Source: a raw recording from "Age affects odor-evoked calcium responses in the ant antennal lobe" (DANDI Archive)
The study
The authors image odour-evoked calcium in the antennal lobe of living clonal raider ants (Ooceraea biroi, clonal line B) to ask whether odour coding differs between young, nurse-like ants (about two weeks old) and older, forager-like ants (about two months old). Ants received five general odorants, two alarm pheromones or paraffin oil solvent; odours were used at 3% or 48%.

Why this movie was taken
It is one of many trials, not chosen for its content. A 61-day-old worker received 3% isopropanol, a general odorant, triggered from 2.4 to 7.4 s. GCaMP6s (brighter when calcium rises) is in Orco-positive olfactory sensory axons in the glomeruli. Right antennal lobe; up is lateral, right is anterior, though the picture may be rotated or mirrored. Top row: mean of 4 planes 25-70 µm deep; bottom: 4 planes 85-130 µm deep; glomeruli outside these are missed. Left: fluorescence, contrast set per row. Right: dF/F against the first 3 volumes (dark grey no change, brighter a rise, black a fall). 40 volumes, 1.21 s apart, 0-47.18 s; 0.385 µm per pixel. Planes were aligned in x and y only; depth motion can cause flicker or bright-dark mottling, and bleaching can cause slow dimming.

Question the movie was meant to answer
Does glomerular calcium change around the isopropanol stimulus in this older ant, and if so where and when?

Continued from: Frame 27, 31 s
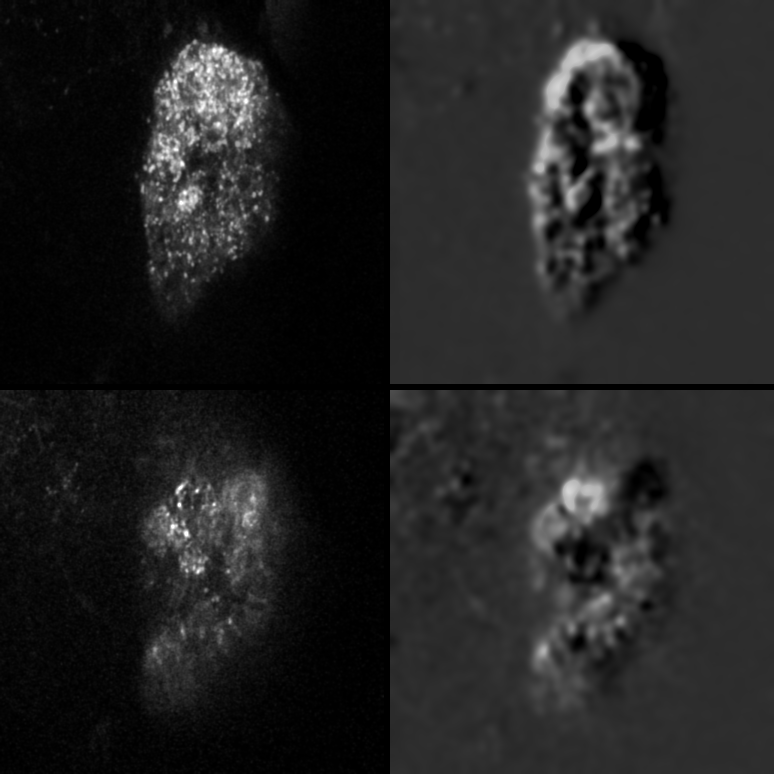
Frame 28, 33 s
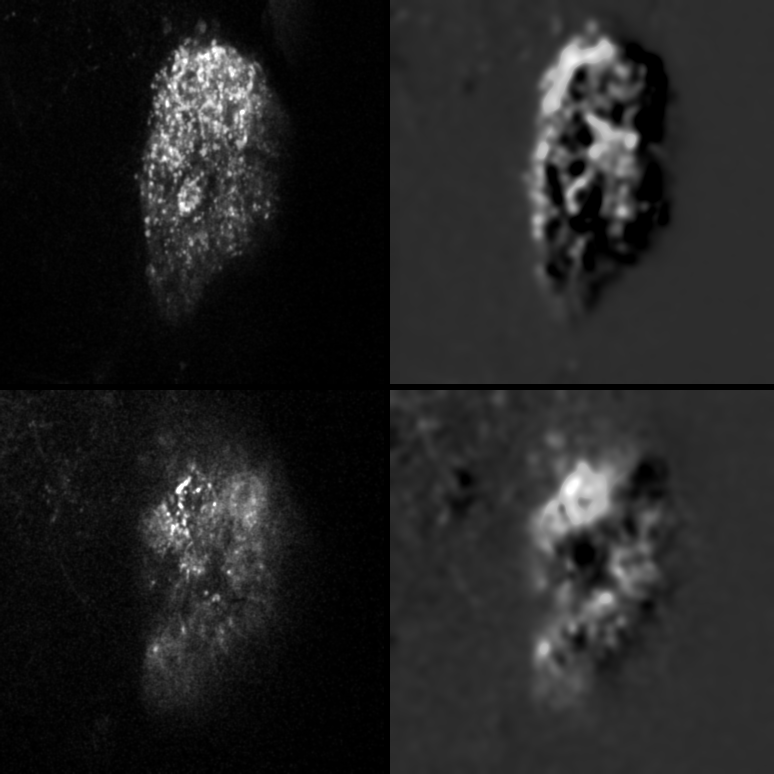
The lobe finishes recoiling from its twitch and probably settles back near the depth it held from 23 to 28 s, so the sensory axons need not have changed their firing. In the superficial planes, the glomerulus beside the core again becomes an oval with a dimmer centre, terminals fill in part of the core, and the forked dF/F patch re-forms nearby, much as before the lurch.

At depth, the ring of terminals gives way to a bright streak along one side with scattered puncta, while the small group nearer the lobe's middle loses its compact shape. This supports the hook being one part of that glomerulus's rim, seen at a different depth. The dF/F there broadens and rejoins the adjoining profile. Spontaneous calcium entry could add to it, but brightness returning together with the earlier anatomy, about 25 s after the pulse, points to focus rather than isopropanol.

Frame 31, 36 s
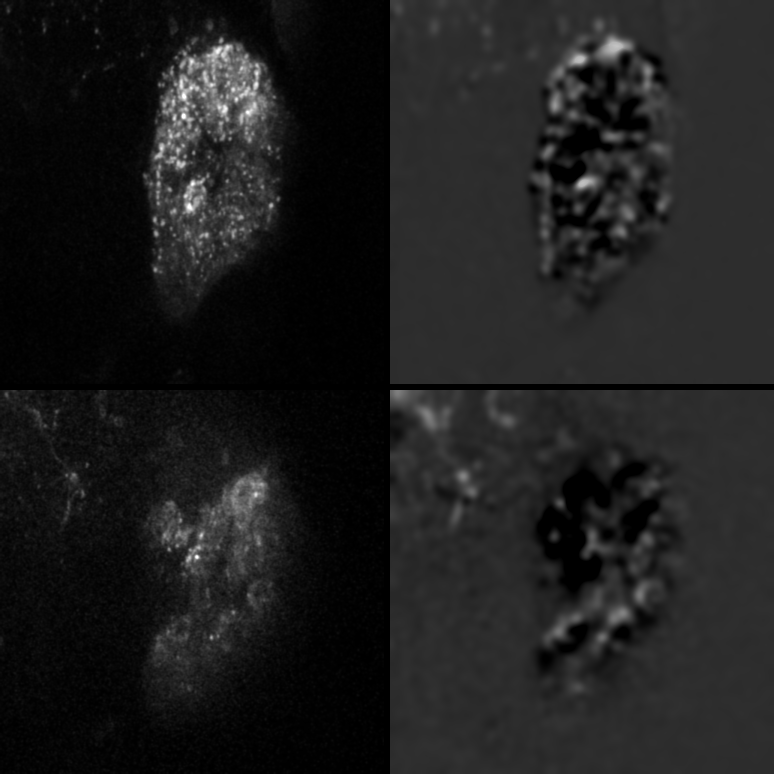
The brain lurches a second time, about seven seconds after the first lurch, so the settled position I described at 33 s lasted only until 35 s. Through 35 s the deep cluster stays strongly bright; within the next volume its hook of terminals disappears, the notch reopens, and dF/F falls below baseline across several neighbouring glomeruli. Silenced axons would dim, but silencing would not bring other anatomy into view: fine branching processes outside the lobe sharpen just as the hook goes, and hollow glomerular profiles become clearer beside the notch and along the far edge. A change in depth explains both.

In the superficial planes the bright and dark flanks collapse in the same volume and the core reopens, so this time both levels move together toward the baseline position. Recurring twitches or gut contractions are the likely cause. Nearly 29 s after isopropanol, the brightening outside the lobe reflects focus rather than a response.

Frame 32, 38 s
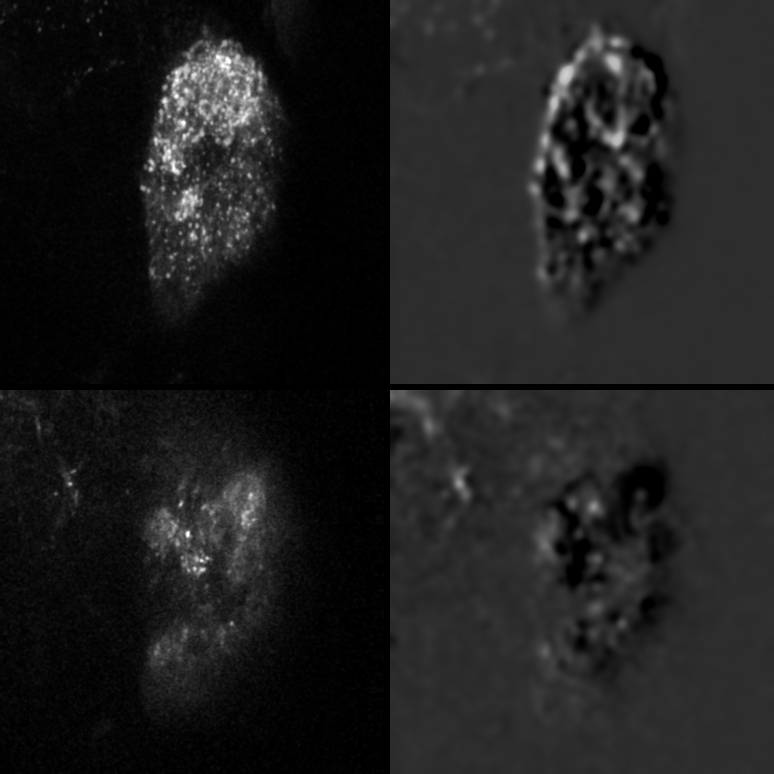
The lobe starts to spring back, but within this volume it recovers only about half of its sideways shift, whereas after the first lurch one volume brought the surface almost all the way. Elastic recoil once a muscle or gut contraction ends would probably produce this. In the superficial planes one edge brightens weakly in dF/F while the opposite edge darkens, and the glomerulus beside the core changes from a small ring to a clump of puncta. Sensory axons firing would brighten whole glomeruli, not redraw the lobe's two edges with opposite signs.

At depth the recoil is also incomplete. A few streaks of terminals enter the notch and part of the dark dF/F lifts, but the hook and the cluster's broad bright band do not return. The hollow glomerulus beside the notch loses its rim and turns darker, while puncta nearer the lobe's middle sharpen into a compact group, as at 19 s. This plane is probably intermediate in depth. About 30 s after isopropanol, none of this suggests a response.

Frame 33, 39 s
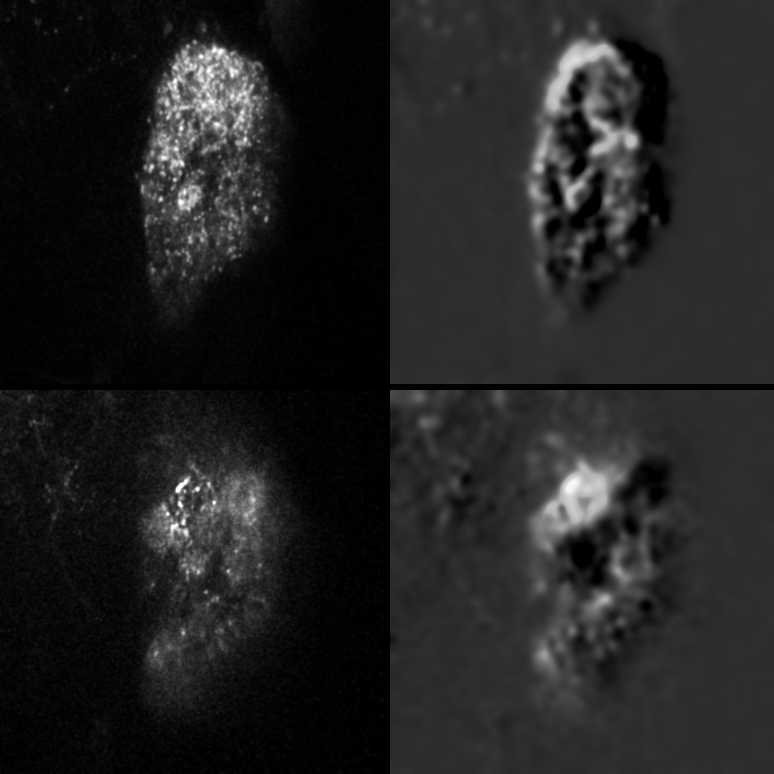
The lobe nears the end of its second recoil: its superficial planes look much as they did at 31 s after the first, so the incomplete return at 38 s was probably just a stage along that path. At depth, the ring of labelled terminals refills the notch within one volume and dF/F there flips to strongly bright, joined by the adjoining profile, already somewhat closer to the 33 s pattern than to that of 31 s. That the same hollow glomerulus reappears after both lurches supports the idea that its axons end mainly in the outer shell, and that the hook is part of its rim.

A spontaneous burst in these axons could add brightness, but would not explain why the compact group nearer the lobe's middle loses its sharpness and the branching processes outside the lobe fade at the same time. In the superficial planes, the bright and dark flanks strengthen, the branching ridge re-forms and the glomerulus beside the core becomes ring-like again. About 31 s after isopropanol, this is anatomy returning to focus, not an odour response.

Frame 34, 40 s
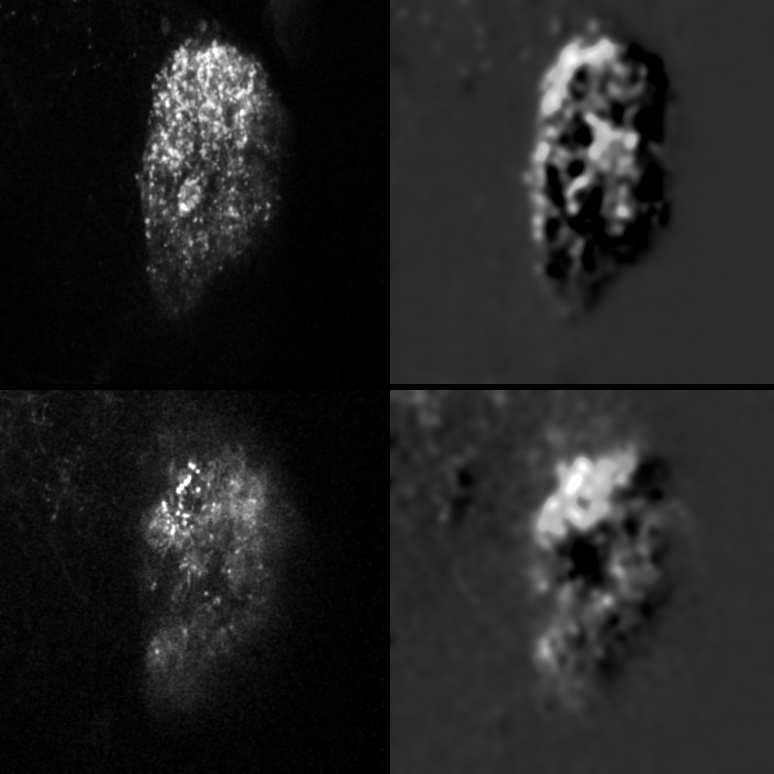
The lobe completes its second recoil at 40 s, passing through the same sequence as after the first lurch. At depth, the ring of terminals opens into a bright streak along one side with scattered puncta below it, much as at 33 s and 35 s, and dF/F spreads from the ring into a broad, irregular band reaching toward the far edge. In the superficial planes, the glomerulus beside the core lengthens from a ring to an oval, terminals fill in part of the core, and the forked ridge thickens into a patch, restoring the arrangement held before each lurch.

Spikes could add calcium to that band, but activity alone would not rearrange the terminals or reshape glomeruli at both levels in the same order twice. An elastically tethered brain returning along a similar path after each contraction would. About 33 s after isopropanol, the broader brightening is most likely refocused anatomy, not a delayed response.

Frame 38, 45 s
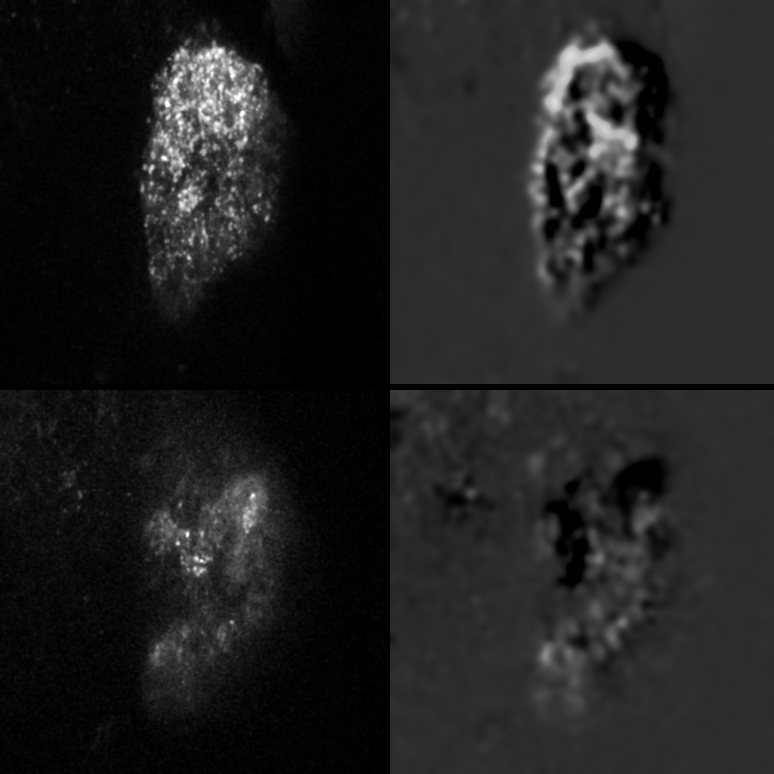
The brain lurches a third time, about eight and a half seconds after the second lurch, having held still from 40 to 44 s. Within one volume the deep cluster's hook disappears, its strong dF/F falls to or below baseline, and the notch reopens. Silenced axons could dim, but here a compact group of terminals sharpens nearer the lobe's middle, and a profile along the far edge gains a brighter, clearer outline, so the deep tissue has probably changed depth.

The superficial planes move less: the oval glomerulus breaks into a clump of puncta and the forked ridge narrows, yet the bright and dark flanks persist, as at 29 s. Intervals of about seven and eight and a half seconds between lurches hint at a recurring muscle or gut contraction, though three are too few to establish a rhythm. About 37 s after isopropanol, the sensory axons still show no recognisable response.

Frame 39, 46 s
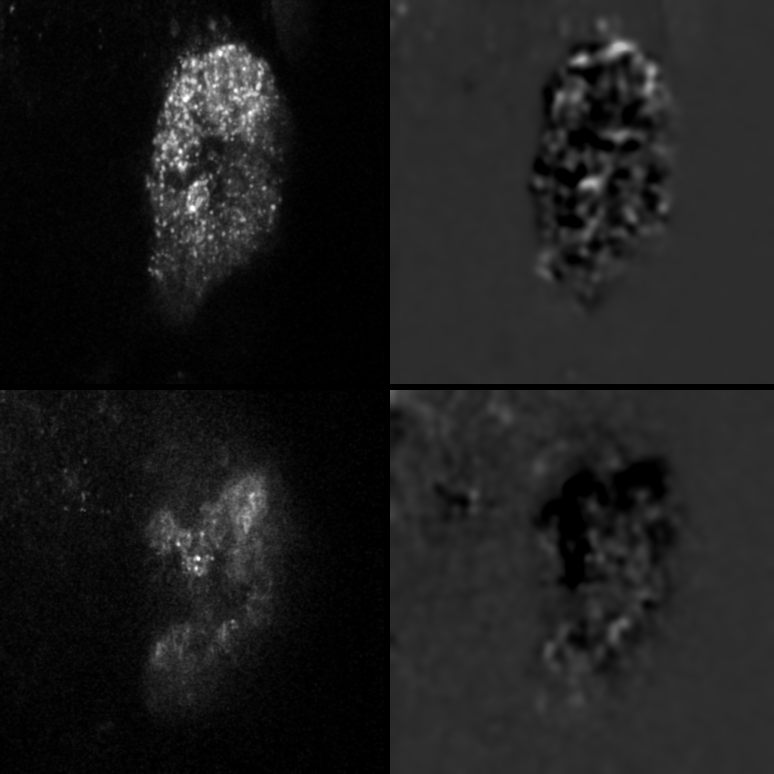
The third lurch carries on into this volume, repeating the two-step course of the first at 29 to 30 s: the deep tissue shifts first, and the lobe's surface then slides back toward its baseline position. In the superficial planes the bright and dark flanks collapse into fine mottling, the branching ridge breaks up, the sparsely labelled core reopens and the glomerulus beside it regains a rim around a dimmer centre. If the superficial planes are scanned first, a contraction beginning partway through a volume would produce this delay without the deep tissue truly leading.

At depth the hook stays missing, and dF/F falls further below baseline across the notch and the neighbouring far-edge profile. Silencing of those axons could contribute, but the simultaneous surface movement favours changed focus. More than 38 s after isopropanol, the sensory axons still show no recognisable response; with movement this large, a weak one cannot be excluded.

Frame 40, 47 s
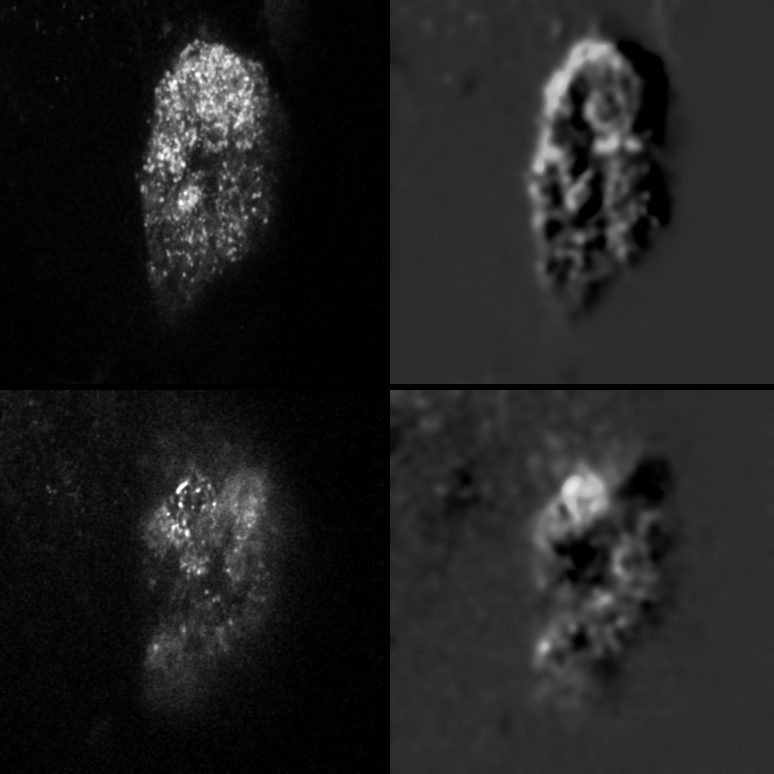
The brain recoils from its third lurch, and the recording ends with the lobe springing back toward its displaced position, on the same course as at 29 to 31 s. Within one volume, a ring of labelled terminals refills the notch at depth and its dF/F flips from below baseline to strongly bright, while the superficial flanks regain their opposite signs. A spontaneous burst could add calcium to that glomerulus, but its return after all three lurches, as puncta outside the lobe fade, points to refocusing. Its hollow outline again fits axons ending mainly in the outer shell. The neighbouring far-edge profile stays partly below baseline, so the deep tissue has probably not fully settled.

Across this trial, then, the older ant's sensory axons show no credible calcium response to 3% isopropanol: the strongest changes follow tissue movement, not odour timing. A weak response, or one in unsampled glomeruli, cannot be excluded.

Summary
In insects generally, an odorant opens receptor-Orco channels in antennal neurons, and their axon terminals in tuned glomeruli take up calcium, so GCaMP6s should brighten there and fade after odour leaves. Here the terminals show their resting glow, and movement dominates. The lobe shifts during the baseline (0 to 2 s). By 4 s, during isopropanol, a deep cluster is bright, but it was already bright at onset and stays so until 18 s. It dims at 19 s and returns at 21 s, as its hook of terminals leaves and re-enters focus; the surface slips and recovers one volume later, so this was probably one brief movement. Three larger lurches follow, at 29 to 30, 36 and 45 to 46 s, each emptying a deep notch. After each, a hollow glomerulus refills it, at 31, 39 and 47 s. The volumes at 0 and 1 s resemble the lurched state more than the settled one, so the baseline probably caught an earlier lurch. That would explain the cluster's high dF/F: its reference was mostly taken with this glomerulus out of focus.

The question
The movie answers only partly. I see no credible calcium rise to 3% isopropanol in any sampled glomerulus. The best candidate, the deep cluster, was bright by odour onset and afterwards follows which terminals are in focus: still bright at 16 s, dark at 30 s, mostly dark at 38 s and partly bright again at 47 s. Its persistence alone is weak evidence, because in this ant's 3% 3-hexanone recording one round deep glomerulus rose smoothly during odour to about 2.6 times baseline and was still twice baseline at 19 s. That rise filled a discrete glomerulus while the surrounding anatomy held still; nothing here does. A faint haze beside the lobe peaks near 5 s, but it climbs before odour and lies outside glomeruli. The superficial flanks follow displacement, dark and bright swapping sides between 0 and 16 s and collapsing at 30 s. This does not prove the axons were silent. A weak response could be hidden by movement or by the unstable baseline, or lie in unsampled glomeruli. One trial also says nothing about age.

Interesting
1. The brain lurches at intervals of about seven to eight and a half seconds late in the trial, then recoils along a similar path; the other recordings of this ant that I compared show no comparably sharp deep lurches. Muscle or gut contractions are possible causes. I am confident of the movement, but not of its cause or rhythm. Faster volumes with an odour-insensitive marker, body video and longer no-odour recordings would test this.

2. The deep glomerulus looks hollow at 31, 39 and 47 s, suggesting axons ending mainly in its outer shell, leaving the core to other neurons. Honeybee axons from hair-like sensilla are mainly restricted to the outer regions of glomeruli (PMC4148592). Confidence is moderate, since a ring of small neighbouring glomeruli could look alike. High-resolution fixed stacks with synaptic and projection-neuron labels would decide.

3. Fine branching processes outside the lobe are sharpest at 36 to 38 s, when the brain lurches, and one long process is faintly visible between lurches, for example at 18 s. They could be stray labelled axons, other GCaMP6s-expressing cells or autofluorescent tracheae. Confidence in their identity is low. Imaging ants without GCaMP6s, and staining for GFP and Orco, would separate these.

